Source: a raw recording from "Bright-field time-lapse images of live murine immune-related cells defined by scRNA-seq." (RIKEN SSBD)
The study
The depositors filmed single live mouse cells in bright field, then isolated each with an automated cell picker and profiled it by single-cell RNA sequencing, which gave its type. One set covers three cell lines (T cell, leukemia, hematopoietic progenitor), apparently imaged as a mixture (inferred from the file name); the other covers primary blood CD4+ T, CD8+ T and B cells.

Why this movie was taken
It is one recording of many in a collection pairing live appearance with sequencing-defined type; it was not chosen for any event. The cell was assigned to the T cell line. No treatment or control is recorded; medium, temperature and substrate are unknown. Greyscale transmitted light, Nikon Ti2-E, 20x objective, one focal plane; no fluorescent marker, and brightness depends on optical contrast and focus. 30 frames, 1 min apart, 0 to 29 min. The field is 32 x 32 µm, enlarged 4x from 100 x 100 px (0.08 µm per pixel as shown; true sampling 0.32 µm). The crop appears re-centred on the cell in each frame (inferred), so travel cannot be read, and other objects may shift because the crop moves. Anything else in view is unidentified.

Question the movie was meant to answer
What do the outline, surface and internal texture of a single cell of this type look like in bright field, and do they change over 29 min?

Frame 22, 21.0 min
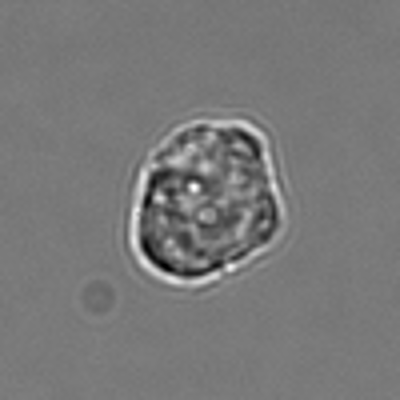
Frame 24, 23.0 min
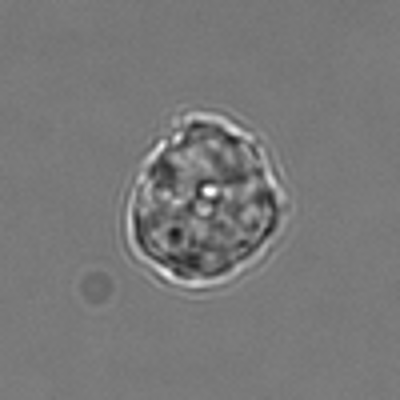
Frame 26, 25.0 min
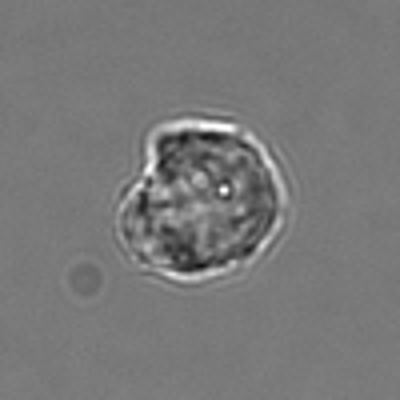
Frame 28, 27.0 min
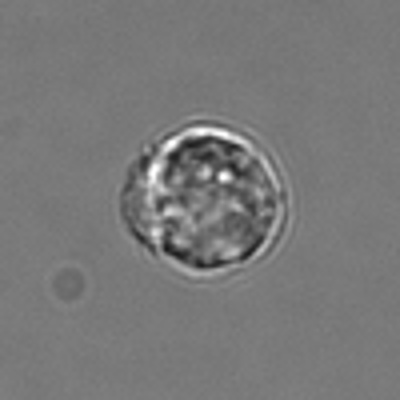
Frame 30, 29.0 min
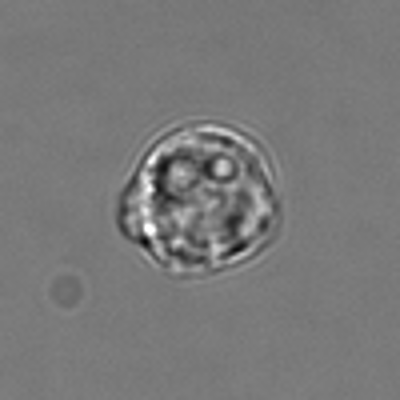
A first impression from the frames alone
The late left lobe may be membrane left behind by a withdrawing body, not an outgrowing bleb. Seen: measured roughly against the particle, the outer left edge does not advance from 24 to 27 min but moves inward by about 2 µm. The right edge moves outward by about 2 µm. The left border of the granular body, the bright arc at 27 min, lies several micrometres inward of where the left edge was at 24 min. Inference: the body and its granules shifted away from the left flank and left a thin, organelle-poor pocket behind, like a trailing or loosely anchored patch. This differs from the notes' reading of a fresh bleb or ruffle, and would mean that a thin, granule-poor margin need not mark protrusion. It depends on the particle being fixed in the dish and on a faint left rim.

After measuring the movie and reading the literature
T cell moved; its thin flank moved too
In one event in one mouse T cell, a thin lobe on the left did not push outward but moved right almost as far as the rest of the cell, so the test for membrane being left behind came out negative.

The test for membrane left behind came out negative, and its direct proof, imaging of attachment or membrane, cannot be run on this movie. What remains is one event in one T cell.

The first reader measured the late left lobe against one blurred particle and suggested that the body withdrew and left membrane behind. The landmark is sound here. A faint fixed background pattern registers all 29 frame pairs of this movie, and against it the particle stays within about 0.2 um from 24 to 27 min. The depositors' re-centring of the crop is thereby undone, and enlargement could not create a shift of this size.

The measurements hold. Over those three minutes the left edge moves about 2.2 um inward and the right edge 2.5 um outward, and the bright inner border on the left ends 5 um inside the former edge. The lobe first appears because the flank above it is drawn in. A net outgrowing bleb is therefore unlikely, although local advances of about 0.7 um occur twice and one-minute sampling could miss fast blebs.

A surface left behind should lag. The rear moved 2.16 um, the centroid 2.34 um and the front 2.47 um, a lag of 0.18 um. In the other five windows of this movie with shifts of at least 1.5 um the lag ranges from -0.55 to 0.67 um. In two other T cells it ranges from -0.47 to 1.10 um (16 overlapping windows) and from -0.27 to 0.53 um (9 windows). The event is ordinary. Nor is the flank measurably granule-poor: with the rim excluded, its texture equals or exceeds that of the body core in two of three frames and is slightly lower in the third.

Some measurements fit the reader better. The outer edge lags the granules by about 0.6 um, and from 26 to 27 min it is nearly still while granules and right edge move on. The inward border also exceeds what translation explains. My inference is that the body rounds or changes height: mask area falls 10 to 14%, and bright arcs later appear on both flanks. A single focal plane cannot separate these, and a fringe could contribute.

In the first two minutes a similar crescent on the right sits on an edge that advances by about 1.1 um. In this cell, two events, one each way, show only that a crescent does not by itself give edge direction.

By eye no clear repeat was seen in five other movies, and the best candidate could not be registered. The record does not discuss the event. The nearest paper opened describes T cells extending a front and retracting a uropod; nothing beyond that is established here.

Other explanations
1. Membrane left behind, attached or loosely anchored (about 7%). For: the one-minute pause (26 to 27 min) and the inward border. Against: ordinary rear lag, outer edge moved 2.2 um with the body, flank texture not lower. Attachment needs reflection interference or a membrane marker; neither can be run here.
2. Outgrowing bleb or ruffle (about 13%). Against: no net left advance over 24 to 27 min. For: two local advances of about 0.7 um (upper left by 27 min, left by 29 min). One-minute sampling could miss a bleb lasting under a minute.
3. Focus or cell height making a border look internal (about 10% as main cause, likely contributory). For: by 28 min bright arcs on both flanks, and granules enlarging to rings by 29 min. Against: the particle's profile is unchanged, which excludes only a global focus change, and only if the particle is in the dish. One focal plane cannot settle it.
4. Particle or crop drift (under 3%): excluded for these frames by the background pattern. If particle and pattern were both dirt in the optics, a stage shift could mimic the movement, but it would carry all edges equally and would not favour a left-behind patch.

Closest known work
Nearest: PMC2808253 (passages opened). T cells migrate by extending a lamellipodium and retracting the uropod; nocodazole-treated CCRF-CEM cells extend progressive blebs, shown by kymographs. Same: T-lineage cells, front advance with rear retraction. Differs: chemokine-stimulated human cells, no thin rear flank examined in the passages read.
PMC3808352 (passages opened): filamin-A-null neutrophils with a tail that fails to retract. Same: a lagging rear. Differs: a long tail in mutant cells.
PMC9337749 (passages opened): review; bleb growth at the front accompanies retraction of the back, with growth over tens of seconds.
PMC7028084 (passages opened): Arp3-knockdown T cells, blebs about 3 um wide expanding in 19 s and retracting in 32 s, none in controls.
What is left as new: nothing established; only an unexplained internal border seen once.

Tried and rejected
Particle drift: rejected.
Rear left behind: rear lag 0.18 um, ordinary.
Granule-poor pocket: a first texture strip gave 21.5 against 21.7 at frame 28 but included rim contrast; the rim-excluded repeat also shows no deficit.
Fixed link between crescent and edge direction: in frames 1 to 3 a similar right-hand crescent sits on an advancing edge, +1.08 um from frame 1 to 3 (spread 0.4), rows following the centroid; against the particle +1.0 um. The fixed-row figure of 1.7 um to frame 4 is less secure: the cell moved vertically, spread is 0.74 at frame 4, and about 1 um is undone at frame 5.
Highest threshold (20) breaks on the faint rim in some rows. The polar edge map was too coarse at notches. other6 displacements in a check are unreliable because registration failed.
Processing: 4x enlargement adds smoothing but cannot create a 7-native-pixel shift; per-frame re-centring hides travel and was undone by registration; no frames were dropped or averaged according to the record. Optical fringes at the 0.32 um native pixel could produce or shift the internal border, so that border is the part most open to artefact.

